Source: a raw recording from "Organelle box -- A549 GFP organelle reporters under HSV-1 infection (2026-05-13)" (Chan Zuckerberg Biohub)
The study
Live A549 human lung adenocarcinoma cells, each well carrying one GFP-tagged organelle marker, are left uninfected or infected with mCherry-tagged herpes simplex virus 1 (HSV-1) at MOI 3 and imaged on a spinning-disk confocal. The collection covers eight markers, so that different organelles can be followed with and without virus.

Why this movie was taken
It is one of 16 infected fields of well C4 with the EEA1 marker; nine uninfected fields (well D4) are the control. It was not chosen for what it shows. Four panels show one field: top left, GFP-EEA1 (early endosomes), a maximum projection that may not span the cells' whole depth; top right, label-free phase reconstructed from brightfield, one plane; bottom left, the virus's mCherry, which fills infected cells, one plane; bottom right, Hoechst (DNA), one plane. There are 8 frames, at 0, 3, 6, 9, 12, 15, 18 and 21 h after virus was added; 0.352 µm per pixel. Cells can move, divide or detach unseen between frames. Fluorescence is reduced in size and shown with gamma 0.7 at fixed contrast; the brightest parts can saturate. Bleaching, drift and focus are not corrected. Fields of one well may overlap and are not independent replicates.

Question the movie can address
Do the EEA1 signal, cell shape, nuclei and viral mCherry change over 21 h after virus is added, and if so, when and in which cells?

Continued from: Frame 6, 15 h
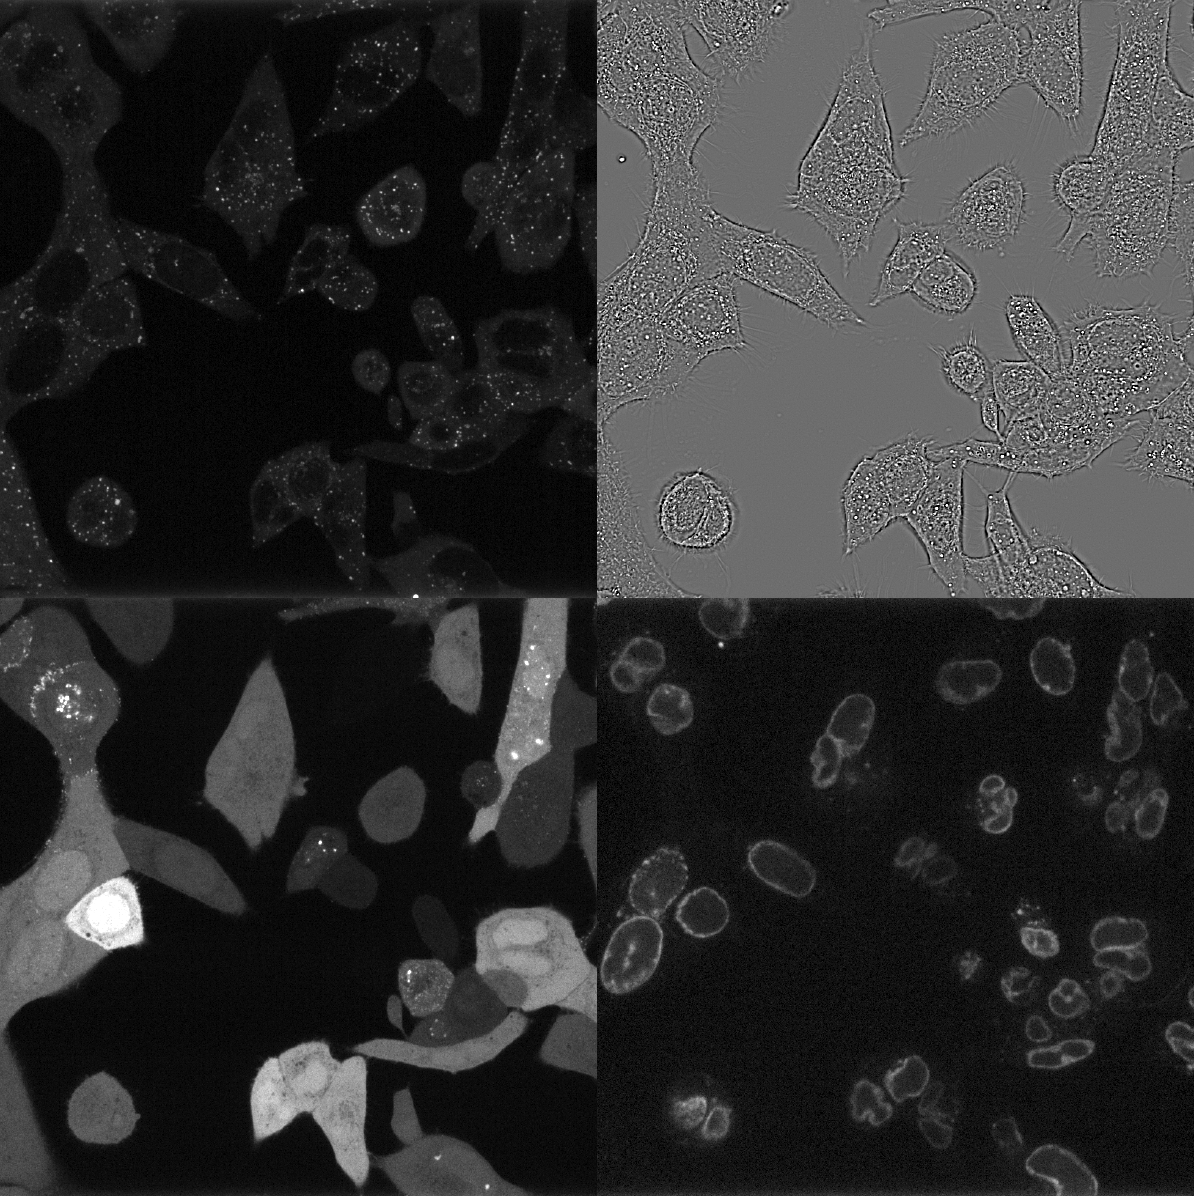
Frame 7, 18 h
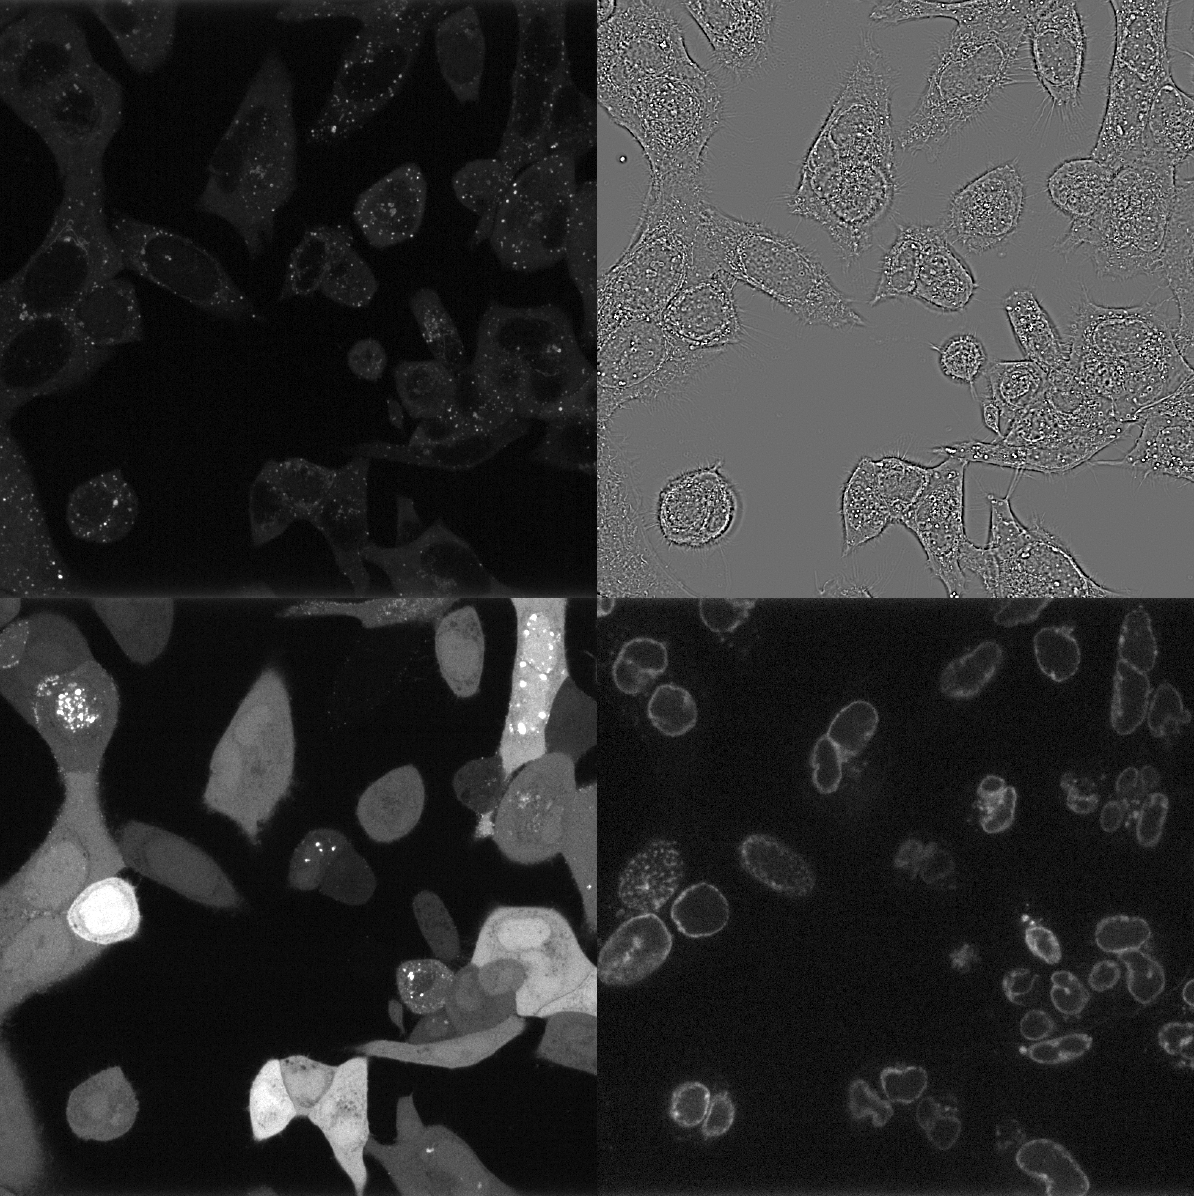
HSV-1 infection continues to mature unevenly, and host cells are losing EEA1 puncta at different rates. The large central cell has lost nearly all its bright puncta, while the neighbouring oval cell keeps several, though fewer than before. Uninfected cells lose little punctate signal over the same hours, and diffuse GFP here falls about as much as theirs, so reduced EEA1 recruitment to membranes is the likely cause; the buried triangular cell complicates the large cell's reading.

The brightest left-hand cell retracts its corners and rounds, with saturating nuclear mCherry filling more of its profile. Near the lower edge, the middle cell is now sharply dimmer than its left neighbour, mainly because that neighbour has brightened, so the two do not share cytoplasm. mCherry puncta grow and multiply in the upper-right elongated cell, possibly through lysosomal uptake or aggregation.

Both nuclei of the lower-left round pair now show clear chromatin rims. Speckling in two left-hand nuclei may instead reflect a section near the nuclear surface. The re-spread upper cell also has a chromatin rim with only very faint mCherry, so a weak reporter does not exclude infection, and sparse mCherry beads now dot its margin. A small cell near the lower edge, rimmed at 15 h, now has a broken, patchy nucleus, possibly dying. The small rounded cell without clear mCherry stays compact with clumped DNA.

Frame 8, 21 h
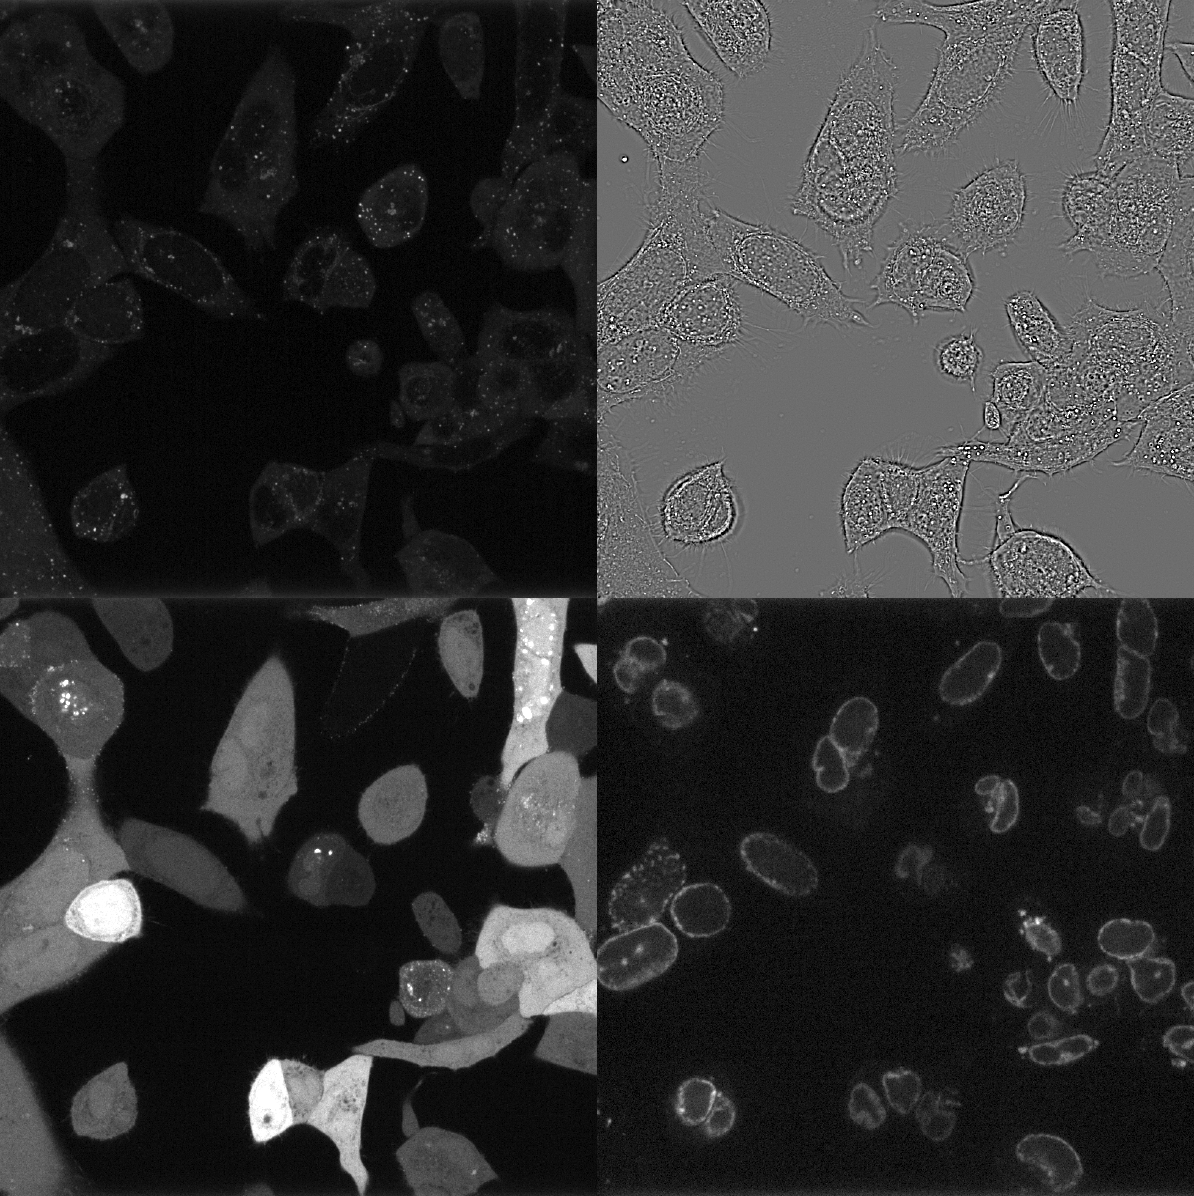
HSV-1 is still remodelling its host cells at 21 h, and although most remain attached, at least one is being lost. Beside the large lower-right cell, which retracts into a compact body, the small neighbour with the broken nucleus has shrivelled to a thin mCherry-positive remnant without visible DNA, so it has probably died.

The re-spread upper cell stays very faint inside, though its mCherry still rises, and beads now line much of its margin. They look attached to its surface, perhaps virus-associated particles or debris from infected neighbours, in addition to weak reporter expression of its own.

The large oval right-hand cell brightens in mCherry, so expression is still rising there. Dark, mCherry-excluding holes are clearer in several cells, probably vacuoles. The narrow cell above the lower-right cluster has a more ragged nucleus, suggesting late damage, though DNA granules lay beside it earlier and focus could contribute.

EEA1 puncta fade further in the left-hand group, the lower-left edge cell and even the mCherry-positive oval cell, which still keeps more than most. Several cells now show fine EEA1 lines or patches around the nucleus instead of scattered puncta. Summed punctate signal per cell area is about 15% of its starting level, while uninfected cells keep over 80%: EEA1 is leaving scattered endosomes in infected cells, at different rates, and bleaching is not the main cause.

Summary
EEA1 tethers early endosomes for docking and fusion. HSV-1 uses the nucleus for transcription and DNA replication, which pushes host chromatin to the nuclear edge and later enlarges the nucleus (PMC6832731). At 0 h these A549 cells formed a spread sheet, rich in EEA1 puncta and without mCherry. By 3 h contacts were loosening and some endosomes looked fewer and larger. By 6 h the sheet had split, many cells had rounded, and a few expressed mCherry, several with chromatin rims and clumps. From 9 to 12 h expression reached most cells and rimmed nuclei became common; the spindle cell's nucleus about doubled in area from 6 to 21 h. mCherry kept rising unevenly to 21 h, saturating one left-hand cell by 15 h. EEA1 puncta declined from about 6–9 h in nearly all cells, fastest in the left-hand group and slowest in the oval and lower-left round cells, and late EEA1 partly formed lines and patches around nuclei. Several rounded cells re-spread by 12–15 h. Most cells remained attached, but the triangular cell left the focal plane and one small lower cell shrivelled by 21 h.

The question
Yes: all four features change, at different times. Shape changes first (3–6 h), widely and partly before detectable mCherry: cell cover falls from about 76% to 49% by 6 h, then stays near 43%. mCherry is visible at 6 h in the triangular, narrow and lower-left round cells and faintly in the left-hand group, is widespread by 12 h and still rises at 21 h. Nuclear rims appear in some cells at 6 h and most by 12–15 h. EEA1 changes from about 3 h, and summed punctate signal per cell area falls to about 60% by 9 h and 15% by 21 h. Three uninfected fields show no mCherry, sheet break-up or comparable spread of chromatin rims; their cells spread and divide, whereas no clear mitosis is seen here. Their puncta keep over 80% of the starting signal, so bleaching explains only a small part. Another infected field repeats the contraction, rims and EEA1 loss. The changes therefore go with infection, but each condition is one well, the inoculum is not controlled for, and rounding and focus still affect individual cells.

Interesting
1. Early contraction partly reverses. The beaded cell of 6 h becomes a spread spindle, and a fringed upper cell re-spreads by 15 h, both while mCherry rises. Infected cells may regain adhesion after an early viral effect; uninfected cells show no such contraction. The reversal is clear, its cause unknown. Test with mock inoculation, UV-inactivated virus and denser imaging.

2. The upper cell has rimmed chromatin by 18 h and an enlarging nucleus, yet its mCherry is only just above background from 15 h, with beads along its margin at 18–21 h. It is probably infected with a weak or late reporter, and the beads may be attached virus or debris. Confidence is moderate for infection, low for the beads. Test by staining ICP4, ICP8 and surface glycoproteins.

3. EEA1 puncta fade far more than the diffuse GFP, which falls about as much as in uninfected cells, so EEA1 seems to leave membranes rather than vanish. The rate differs: from 9 to 21 h the oval cell keeps about a quarter of its punctate signal, the large neighbour about 15% and the brightest left-hand cell about a tenth. In other cells HSV-1 gathers early endosomes beside the nucleus in mid-infection (PMC7948757), which may relate to the late perinuclear EEA1. Confidence is high for the loss, moderate for the mechanism, since cell thickness differs. Test with full-depth stacks, a PI3P probe, endogenous EEA1 staining and a transferrin uptake assay.

